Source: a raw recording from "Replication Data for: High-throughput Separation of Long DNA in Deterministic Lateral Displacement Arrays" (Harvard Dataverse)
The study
The authors pump stained, purified DNA of different lengths through PDMS micropillar arrays (deterministic lateral displacement, designed to sort by size) and record where the DNA travels across the array at different pressures and concentrations. There are no cells or enzymes; transport is passive.

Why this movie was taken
It is one of a series filmed at inlet and outlet over a range of pressures, to measure lateral DNA distributions. The sample mixes phage T4 DNA (166 kbp, 8 µg/mL) and phage lambda DNA (48.5 kbp, 24 µg/mL), fed in along one side next to DNA-free buffer (about 1x TE with Pluronic). Grey is widefield fluorescence, FITC filter, showing YOYO-1-stained T4 DNA only; lambda was filmed separately. Pillars are unstained (pitch about 18 µm, gaps 2.8 µm, row shift 1/50). Outlet region, 100 mbar, about 640 µm/s in the gaps; flow inferred bottom to top. 10x, 1.6 µm/pixel; 148 raw frames, 101.7 ms apart (14.96 s), exposure 100 ms, so moving DNA is blurred and apparent pattern motion may be aliased. Flow start time is unknown.

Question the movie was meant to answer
Where across the array width does the T4 DNA leave at this pressure, and how steady is its stream?

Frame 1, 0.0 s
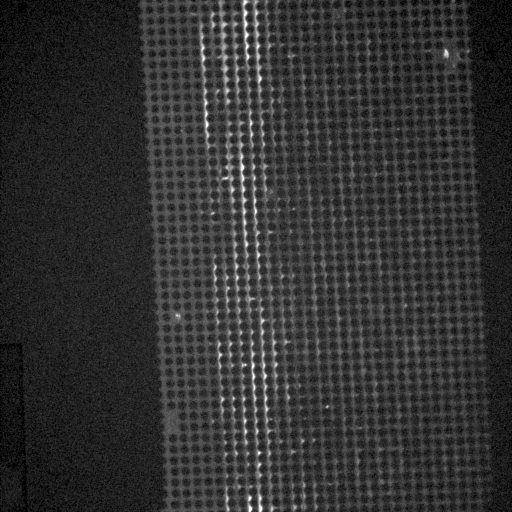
The system is a passive sorter for long DNA. T4 molecules are flexible coils, stained with YOYO-1, carried through a micropillar lattice whose rows shift sideways by 1/50 of the pitch. In such arrays, an object smaller than a critical size (about 0.6 µm here by the usual empirical formula for rigid spheres) follows the flow. A larger one is bumped by each pillar and drifts along the tilted lattice. A relaxed T4 coil, about a micrometre or more in radius, should be bumped, but fast shear can stretch it and change its effective size. Lambda DNA shares the channel unseen. The movie tests where T4 leaves at 100 mbar and how steadily.

T4 is already flowing in an established stream. Most of it occupies about five neighbouring lanes, roughly a fifth to a third of the width from the left wall, while fainter lanes farther right carry a minority. Within the stream the DNA is uneven: bright stretches about ten pillars long start and stop along single lanes, longer than the three to four pillars one molecule should blur across, so they probably hold many molecules. Short cross-links between lanes and compact spots may be DNA held on pillars; later frames can test that. A single frame cannot show steadiness.

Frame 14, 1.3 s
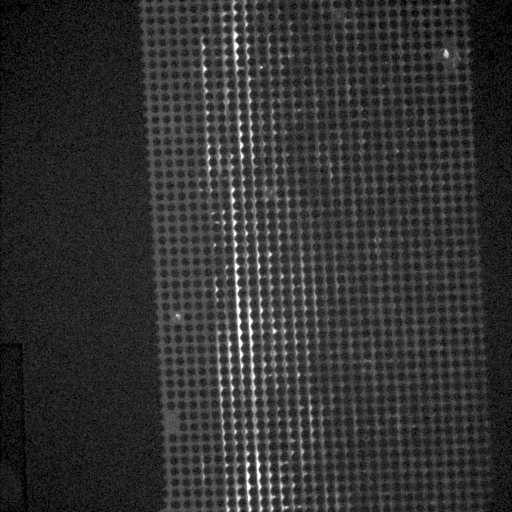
The T4 stream holds its place but not its shape, and it is strengthening. The DNA stays centred on the same part of the array, while its load redistributes: the brightest pair of lanes now lies about one lane closer to the left wall, and three to five lanes on the inner side, sparsely filled before, carry clear signal in the upstream half. That broadening enters from upstream near 0.9 s, and its leading edge advances at roughly 500–600 µm/s, close to the expected flow speed, so it looks like a parcel of laterally dispersed DNA being carried through. Total T4 signal entering upstream is now about one and a half times that at the start. The loads are irregular and keep their order as they advance, so the bottom-to-top motion is real and not an aliased pattern.

Clumpy feeding upstream could cause this. So could elasticity among long coils. In other pillar arrays DNA forms waves, but with lambda at 400 µg/mL [PMC10893274], over ten times the total DNA fed here, so strong crowding is uncertain. Most of the cross-links and spots within the stream have changed, so they are mostly transient rather than permanently stuck DNA; two isolated spots outside it have not moved.

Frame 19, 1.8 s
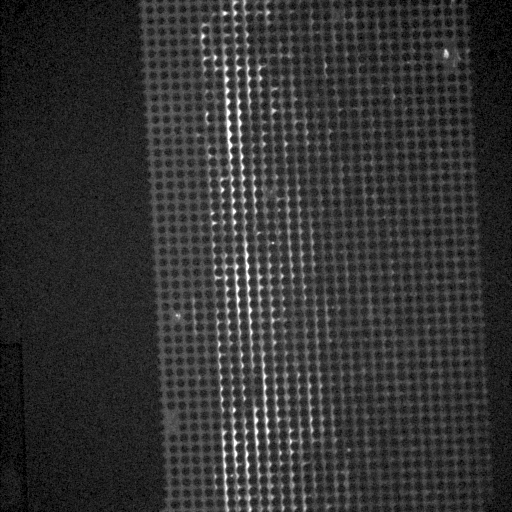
The T4 stream keeps its overall exit position while loads of different shape travel through it at different speeds. The outer lane of the brightest two-lane stretch moves downstream two to three pillars per frame, its leading end advancing about 11 rows in 0.5 s, or roughly 400 µm/s. Loads in the next lane inward gain nearly four rows per frame (about 670 µm/s). Neighbouring lanes can therefore carry DNA at clearly different rates, probably because molecules close to the pillars lie in slower flow than those in mid-gap.

The dispersed inner DNA follows into the downstream half. At the upstream end the load is now shared over four to six lanes, with more in the outer left ones, so another broad passage is arriving.

The loads advance in their own lanes, so little DNA seems to pass sideways between heavy lanes here. The short cross-links where the pattern changes could be DNA held or slowed behind single pillars. The lateral pattern appears to be delivered from upstream, by uneven feeding or by wave-like motion of the solution. The two isolated spots remain fixed, consistent with stuck DNA.

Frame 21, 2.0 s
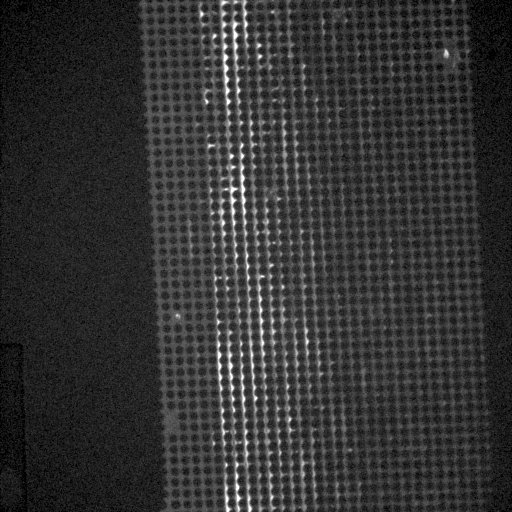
The T4 DNA is still leaving at the same part of the array, about a quarter of the way in from the left wall, and the broad passage noted at the upstream end is now travelling through. It keeps three or four lanes on the outer left side heavily loaded as it reaches mid-array. The broad passage and the dense two-lane stretch ahead of it now advance at similar rates, roughly three rows per frame (about 490–600 µm/s). The slower lane seen earlier has caught up, so its lag was temporary. That fits molecules shifting between faster and slower parts of a gap better than a lane that is permanently slow.

At least two small spots within the stream stay on the same pillars while bright lanes pass them. These are probably T4 molecules or clumps briefly held on pillars, so not every spot in the stream is moving DNA.

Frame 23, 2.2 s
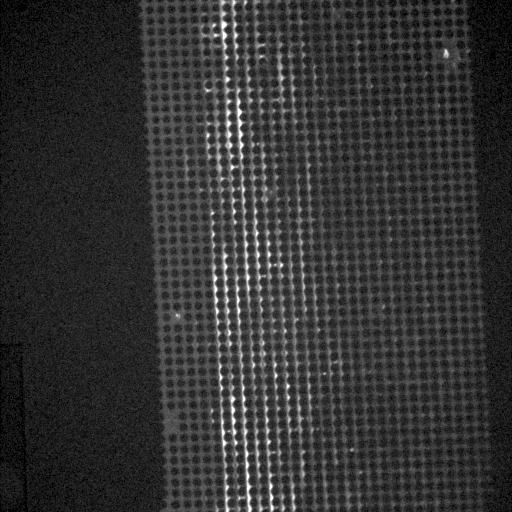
The T4 DNA keeps its exit position while separate density passages pass through it. The passage loaded in the outer left lanes is now crossing mid-array. Loads in the main lanes gain between about five and a half and seven rows in 0.2 s (roughly 490–650 µm/s), so neighbouring lanes run at similar but not identical rates, close to flow speed. At the upstream end, the load now reaches farther into the inner lanes, so the next passage is distributed differently.

Some T4 DNA is being held on pillars. Several spots and short cross-links stay at the same gaps as the passages go by, one signal near the outlet end now curls around a single pillar, probably a snagged coil, and one bright cross-link disappears, perhaps released. The links tend to reach from one lane into the still space behind a pillar on its inner side. That is where flow is slowest, so they could be hooked molecules, DNA lingering in slow fluid, or molecules slipping past a pillar toward the next lane.

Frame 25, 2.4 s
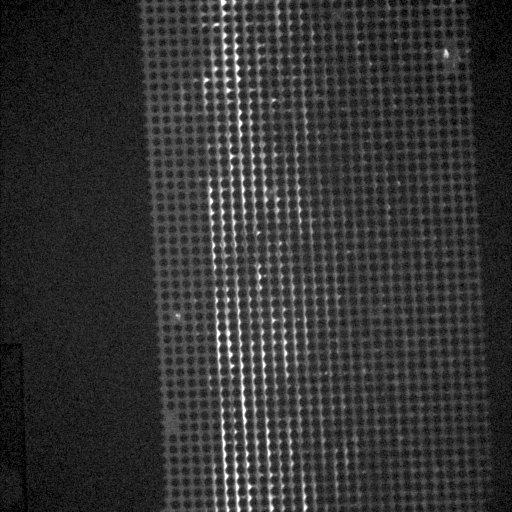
The T4 stream still exits at the same place, but its load is being handed from a narrow passage to a broader one. The dense two-lane stretch is moving out past the outlet end, trailed by DNA spread over about five lanes. The outer-left passage behind it advances about six to seven rows in 0.2 s (roughly 550–650 µm/s) in its outer lanes. Upstream, the load now reaches one lane farther out on the left and brightens in an inner lane, while the total entering stays well above that at the start.

Held DNA can delay what follows it. In the outermost lane near the outlet, a short parcel reached the pillar that held the curled coil. Its front then stayed put for a frame while its rear kept closing up, and the curl is no longer distinct. Incoming DNA is probably slowed or caught there. A mid-array cross-link vanished, while one near the outlet persists, so holding times differ from site to site.

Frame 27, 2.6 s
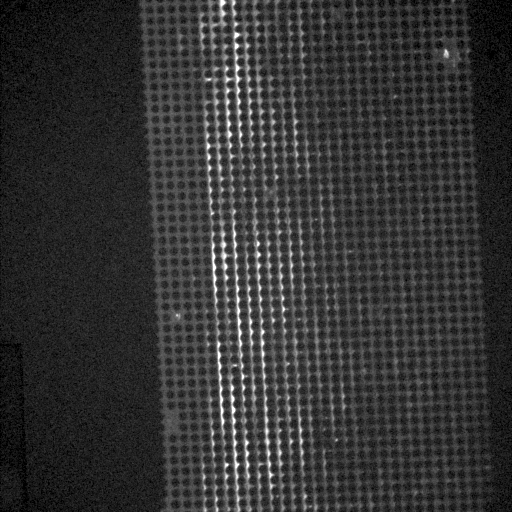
The T4 stream still leaves about a quarter of the way in from the left wall, and the broad passage is replacing the narrow two-lane one there. Its outermost lane gained roughly five to seven rows in 0.2 s (about 450–630 µm/s), and a weak parcel near mid-channel about five.

DNA can snag without blocking its lane. Near the outlet, the parcel that seemed stalled has moved on, but a bright spot with a short sideways tail stays at the same pillar, probably DNA left hooked there as the rest flowed by. Another compact clump, in an inner lane of the stream at mid-array, creeps only about one row per frame. It may be held briefly again and again, or may be riding against the pillars, where the flow is slow.

Upstream, the stream is spreading outward: its outer edge, about a fifth of the way across until 2.3 s, now lies one to two lanes nearer the left wall, so the feed is both heavy and widening.

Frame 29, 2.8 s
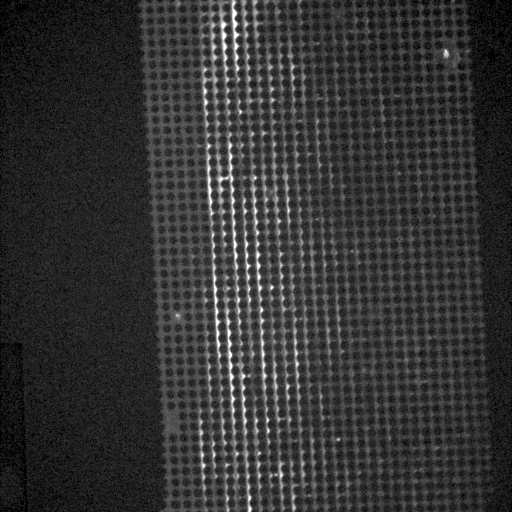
The T4 stream still leaves in the same part of the array. The broad passage is now going out past the outlet end, with its heaviest lane there one lane farther in than 0.2 s ago. A thinner stretch follows, then another loaded passage whose front has gained roughly four rows. In the outer-left lane, the trailing end of a dense parcel upstream of mid-array gained nearer six (about 500 µm/s). Most loads therefore travel near flow speed, some a little slower. The DNA that appeared on the far left upstream has advanced about four rows and stays in its lane; it marks the leading edge of a stream whose outer side is moving steadily toward the left wall.

Pillars are both catching and losing DNA. Between two heavily loaded outer lanes, a new cross-link appeared and stayed at the same gap for two frames, probably T4 snagged from the dense flow. Farther upstream, one of two neighbouring held spots vanished while the other stayed, and the hooked spot near the outlet no longer stands out. Captures are therefore often brief, and have not visibly blocked the stream.

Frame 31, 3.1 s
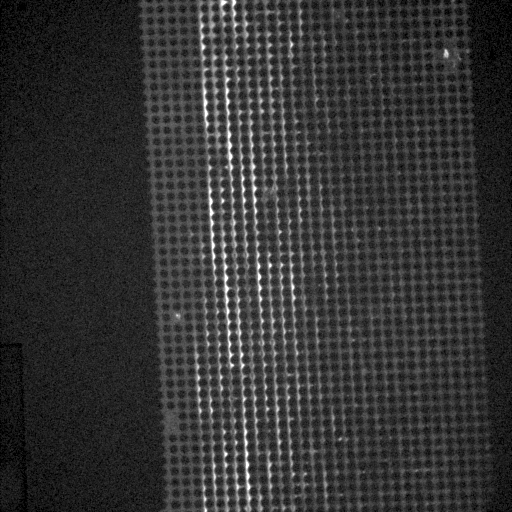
The T4 stream keeps its place, but its exit shifts slightly toward the left wall as the broad passage drains out. At the outlet end, the heaviest load had been in a lane just over a quarter of the way across. DNA now also leaves in a lane about three farther out, near a fifth of the way. The inner-lane passage behind advances about five rows in 0.2 s (roughly 450 µm/s), and the far-left DNA about six, still in its own lane. A thin gap within the dense outer-left lane moves about six rows and stays open. These parcels are therefore largely carried along at about flow speed, with little mixing between lanes over this distance.

The cross-link between the two outer lanes fades and is gone, so that DNA was probably released. A compact spot on the inner side stays at its pillar but becomes dimmer and more elongated, perhaps a held coil being stretched by the flow.

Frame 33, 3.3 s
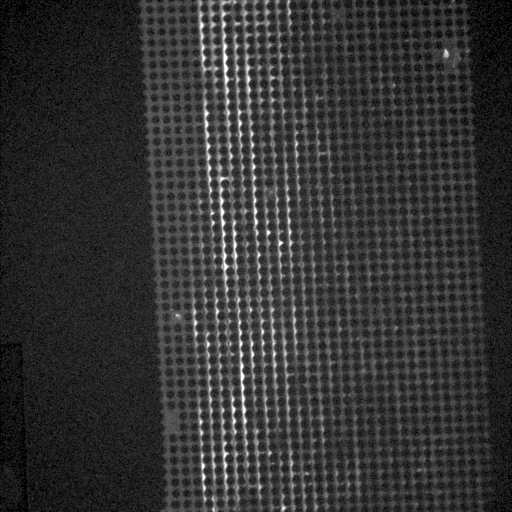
The T4 stream now leaves mainly through two outer-left lanes, about a fifth and a quarter of the way across, with weaker DNA exiting nearer mid-width. The gap behind the outermost exiting load has moved downstream about five rows and is still open, so the exit is about to be interrupted in that lane. In the next outer lane, a dense parcel gained about seven rows in 0.2 s (about 620 µm/s), while the far-left DNA gained only three to four. My remark that parcels largely share one speed was therefore too simple: over a few tenths of a second, lanes can differ twofold.

Snagging continues. A cross-link between the two outer lanes appeared around 3.2 s and brightened at the same gap as dense DNA drew up behind it, probably a T4 coil or clump draped over a pillar. Farther in, two compact clumps in neighbouring lanes creep one to two rows per frame, slower than the main parcels, perhaps by catch and release or by riding in slow flow beside the pillars. The dimming held spot upstream has disappeared, probably freed.

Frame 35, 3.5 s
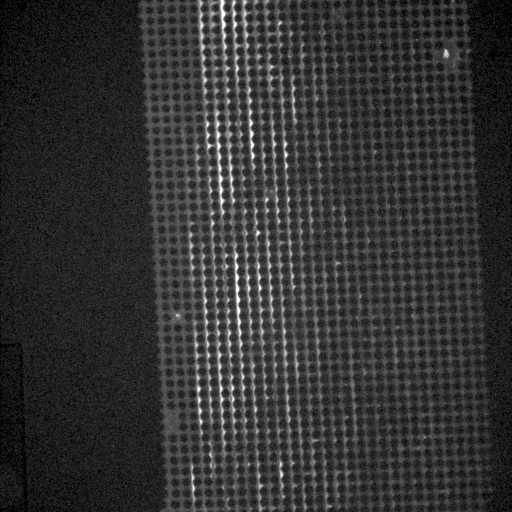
The T4 stream keeps its exit zone, but exit is now concentrated in about four lanes, from a fifth to just under a third of the way across, while the weaker exit near mid-width has faded. The interruption I expected in the outermost lane did not show: that lane carries DNA to the outlet end in every frame, so its gap left or filled in quickly.

Held DNA does not stop the load around it. The cross-link between the outer lanes held its gap for another frame, then vanished, while the front of the dense parcel beside it passed at a steady two to three rows per frame. An inner clump crept one row, then two.

The far-left DNA gained about seven rows (roughly 620 µm/s), so its earlier slowness was temporary. Upstream, the outer load ends abruptly. Over about a second its outer edge had crept from a fifth to about a tenth of the width from the left wall, and within 0.2 s the dense outer lanes give way to sparse strands spread to mid-width: a thinner feed is arriving.

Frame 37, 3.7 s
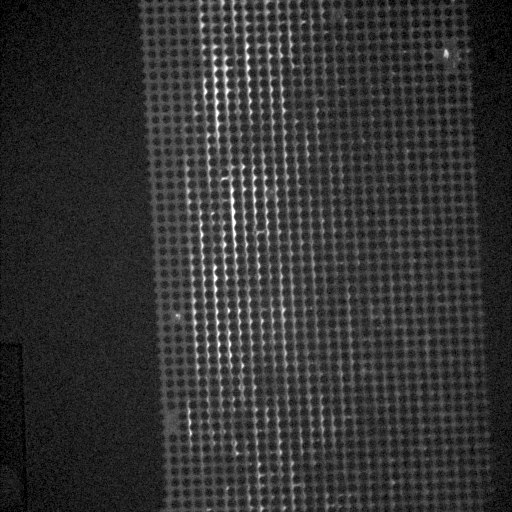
The T4 stream now leaves through about eight lanes, from a fifth to nearly half of the way across, because the dense outer-left loads have partly drained and more evenly shared DNA has followed. The trailing end of the heaviest outer lane, the far-left DNA and the front of the dense inner parcel each gained about six rows in 0.2 s (roughly 500 µm/s or a little more). Over this interval the parcels move at similar rates, near flow speed.

Holding is clear at mid-array. A compact inner spot stayed at one gap for three frames and lengthened sideways into a link between two lanes, probably a T4 coil or clump drawn across a pillar; the same gap held a spot at 2.4 s. Another cross-link remains where the heaviest lane's tail passed, perhaps DNA left hooked.

Upstream, the total T4 signal has dropped to about half of its level at 2.5–3 s. The outer lanes are sparse and the load sits farther in, so the feed has both thinned and moved inward, and it has done so suddenly after building up for more than two seconds.

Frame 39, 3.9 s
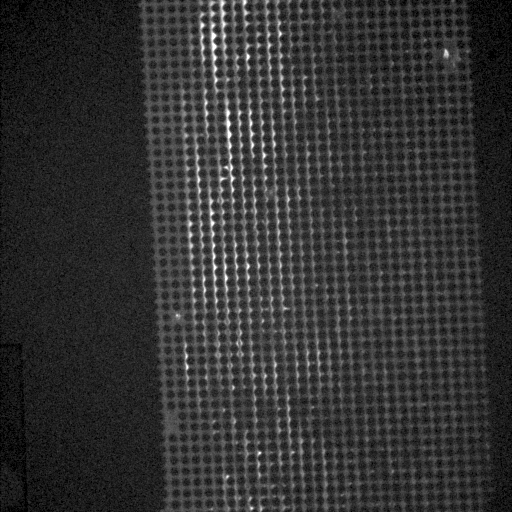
The T4 stream is sending its heavy outer-left load out again, so exit shifts from eight fairly even lanes toward three or four, about a fifth to a quarter of the way across, with weaker DNA out to about two-fifths. The load in the heaviest outlet lane gained about five rows in 0.2 s, the inner dense parcel about six and the far-left DNA about six (roughly 450–550 µm/s). Similar rates for a second interval favour carriage by the flow. The total leaving is now near twice that at 0.5–1 s, as the heavy, widened part of the stream reaches the outlet end.

Capture and release continue. The cross-link beside the inner dense parcel kept its gap and gained a second bright point one row ahead, probably DNA hooked around that pillar. The sideways link farther in has faded, probably freed.

The thinner feed now fills roughly the upstream two-fifths, spread from a fifth to half of the width. There, a few compact spots hold or creep by about a row, so snagging probably does not require the densest flow.

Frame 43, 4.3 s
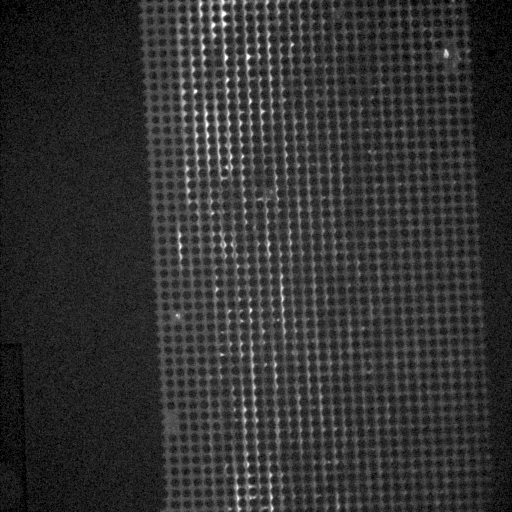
The T4 stream keeps its exit zone but spreads to about eight lanes, roughly a sixth to two-fifths of the way across, as the dense outer-left load moves out. That load's tail, an inner streak upstream and the far-left DNA each advanced 10–12 rows in 0.4 s (about 430–520 µm/s). The far-left DNA moved steadily, passing a long-stuck spot without visibly snagging, as expected for DNA carried by the flow in mid-gap. In contrast, a paired, ladder-like signal straddling neighbouring lanes moved only one and a half to two rows per frame, perhaps DNA spanning a pillar.

Holding times vary widely. The cross-link beside the dense load kept its gap throughout, brightest as the load passed and dimmer afterward, so some captures outlast the brief ones. A new link formed beside a fixed hazy patch, possibly a pillar defect or adsorbed DNA, while two compact upstream spots paused and then disappeared, probably freed.

The thinner feed was temporary: denser DNA now enters in three or four lanes, about a fifth to a third of the way across.

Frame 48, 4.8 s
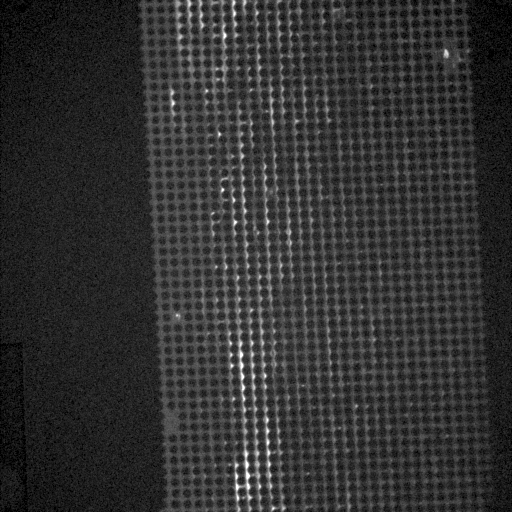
The T4 stream stays in its zone, but its exit has shifted about two lanes toward the left wall as the outer-left passage drains. Its heaviest outlet lanes now lie roughly an eighth to three-tenths of the way across, repeating at the outlet, about 1.3 s later, the outward drift seen upstream. Its outermost tail advanced about 13 rows in 0.5 s (roughly 450 µm/s), consistent with carriage near flow speed. Thinner DNA follows at mid-array, then a compact new load in four or five lanes, about a fifth to a third of the way across, so the upstream supply remains uneven. The far-left DNA kept its lane but slowed from about three to two rows per frame and shortened, perhaps drifting into slower flow beside the pillars or partly relaxing.

Where the dense outer load passed, two small signals stayed near the same pillars throughout and look curled around them. At the outer one, a small spot has been there unchanged since the start, so it is probably permanently stuck DNA or a pillar defect. The other comes and goes, and is probably T4 left hooked while neighbouring lanes keep flowing.

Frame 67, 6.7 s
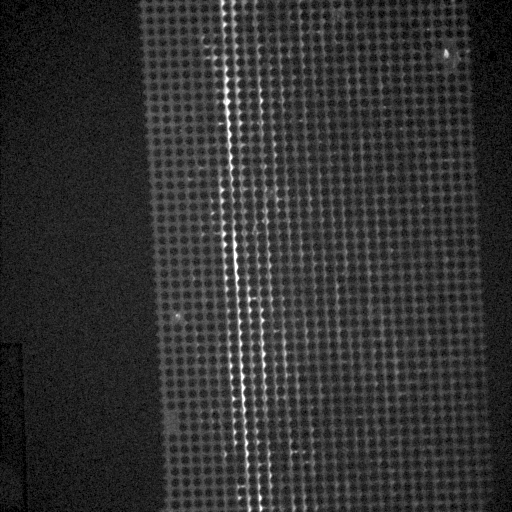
The heavy, wide T4 passage has ended and the stream has narrowed. Near 5 s its outer-left load left abruptly and the total leaving fell to about half of its peak. The compact load then crossed the array at roughly 500–600 µm/s, and more DNA followed it. By now about two lanes carry most of the molecules along nearly the whole visible length, leaving just over a quarter of the way across, and the outer-left exits are almost empty. Weaker lanes still reach about two-fifths. At flow speed this interval is about one full replacement of the DNA in view, so the feed upstream has become lighter overall and narrower. The stream was widest when its total load was greatest, so crowding of long coils could contribute to the spreading.

The far-left DNA left by 5.2 s in its own lane, so its slowing did not end in capture. A few faint stragglers beyond the outer edge behave differently: one creeps at only about 110 µm/s on the same track that the far-left load took at about 470 µm/s, probably a molecule dragging along the pillars. The outer held spot is unchanged, while the other curled site keeps catching and losing signal.

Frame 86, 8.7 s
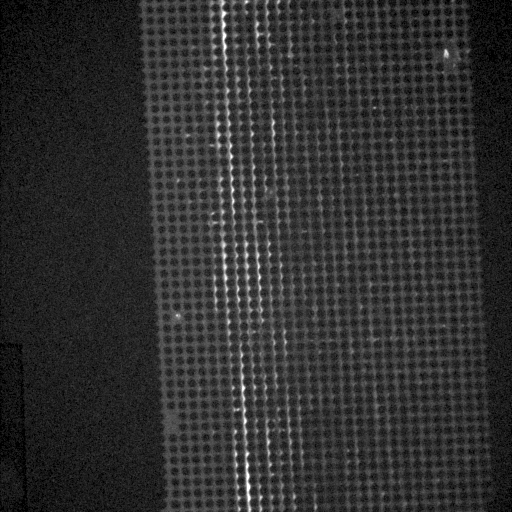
The T4 stream has lost its two-lane form but kept its main exit. One heavy lane still leaves about a quarter of the way across, while its former partner has weakened and more DNA now leaves in lanes out to nearly two-fifths. Narrow, dense DNA kept coming until about 7.7 s. A broader passage over about four lanes then entered upstream around 8.0 s and has reached mid-array, again near flow speed. Behind it, one dominant lane with weaker neighbours follows. The total load is still falling, to roughly two-fifths of its 4 s peak upstream, so the stream is now both thin and uneven.

The lane pattern was already broad when it came into view, so the redistribution probably begins upstream, by uneven feeding or collective motion of long coils, rather than here.

Beyond the outer edge, faint stragglers slow down as they advance, linger on the inner side of their lanes and form short sideways links. Around 7.5 s one curl near the outlet moved around a pillar to its inner side and merged with the next lane. Some links may therefore be molecules slipping one lane inward, as those following the flow should, rather than snags. The outer mid-array spot is fixed, while signal beside it comes and goes.

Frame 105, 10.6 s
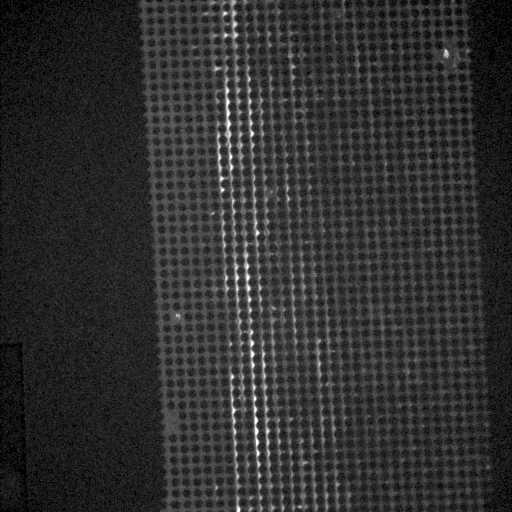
The T4 stream keeps its main exit, but passages of different width still alternate within about a second. The broad passage drained first, and the single heavy lane behind it reached the outlet end near 9.6 s. A shorter load spread over about four lanes followed. Most DNA now leaves through two lanes just over a quarter of the way across, and the exits out to two-fifths have weakened. The total leaving passed through its lowest value near 10.1 s, less than a third of its peak near 4 s, so the supply itself is unsteady and not just its position.

From about 9.6 s, the feed also brought a minority of T4 into inner lanes, now reaching about half the width upstream while the heavy lanes stay put. Stretched coils or broken T4 fragments, both less strongly bumped, could explain these stragglers, as could a laterally spread feed; brightness alone cannot separate them.

At the outer mid-array site only the small fixed spot remains, the passing signal beside it having gone. A cross-link now bridges the two heavy exit lanes, while most earlier ones are gone, so capture still does not visibly divert the stream.

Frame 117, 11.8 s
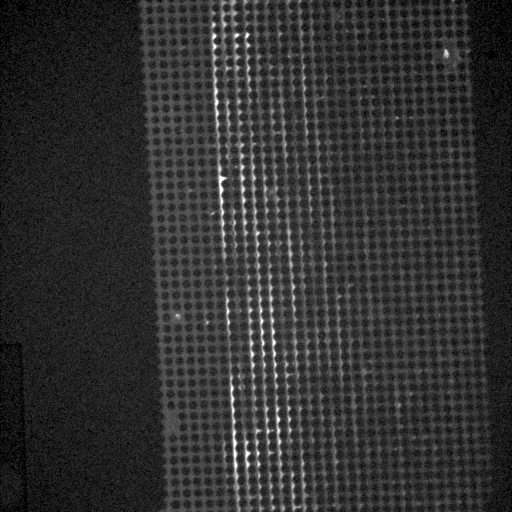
The T4 stream has broadened again, and its outer edge has shifted about one lane toward the left wall. A dense load in the outermost heavy lane crossed some 32 rows in 1.0 s (roughly 570 µm/s, again near flow speed). DNA now leaves mainly through four lanes, from just over a fifth to a third of the way across. Upstream, the supply is already spread over about six lanes, and the total entering has risen by about half since 9 s.

The stragglers noted earlier have reached the outlet end at nearly half the width, keeping to their own lanes. Lane-keeping is what bumping predicts, but with a 1/50 row shift a molecule following the flow would slip only about one lane over the 47 or so rows in view, so this is weak evidence. Their inward position must therefore mostly have arisen upstream.

A compact inner clump stayed at one gap for about 0.6 s, then disappeared, probably freed. The cross-link between the former exit lanes is gone, and the fixed spot at the outer mid-array site is unchanged. On another pillar nearby, which has held signal repeatedly since the start, a bright spot sits in the dense outer lane.

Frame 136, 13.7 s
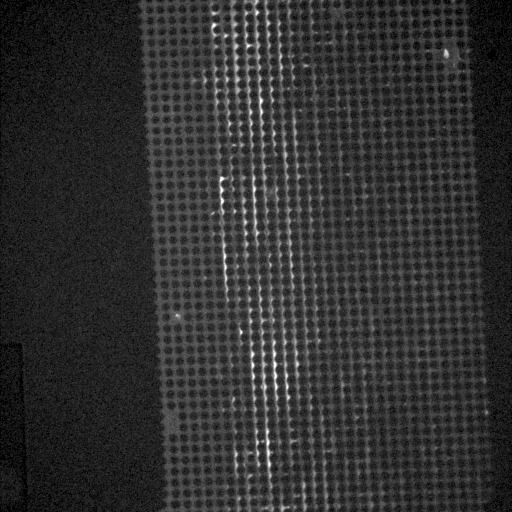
The T4 stream now leaves across about six lanes, from just over a fifth to about two-fifths of the way across, with the heaviest exits nearer a third than a quarter. The broad supply seen upstream at 11.8 s crossed as nearly continuous lanes until about 12.8 s, then broke into shorter loads. The outermost heavy lane carries only separate parcels, and sparse, inward-shifted DNA follows upstream. This fits uneven feeding or collective motion upstream rather than spreading here.

DNA beyond the outer edge is slow. One compact parcel there has advanced at about 300 µm/s since 11.8 s, and a fainter one farther out has slowed from about 240 to 160 µm/s while sitting toward the inner side of its lane. Both are probably dragging along the pillars, where the flow is slow.

Two parcels in the outermost heavy lane suggest local holding too. Between 13.4 and 13.7 s the rear one gained eight to nine rows (about 500 µm/s), while the front one gained about five and ends at a bright sideways link. That same pillar carried a bright spot at 11.8 s, so it may snag passing coils repeatedly. The inner stragglers have mostly left.

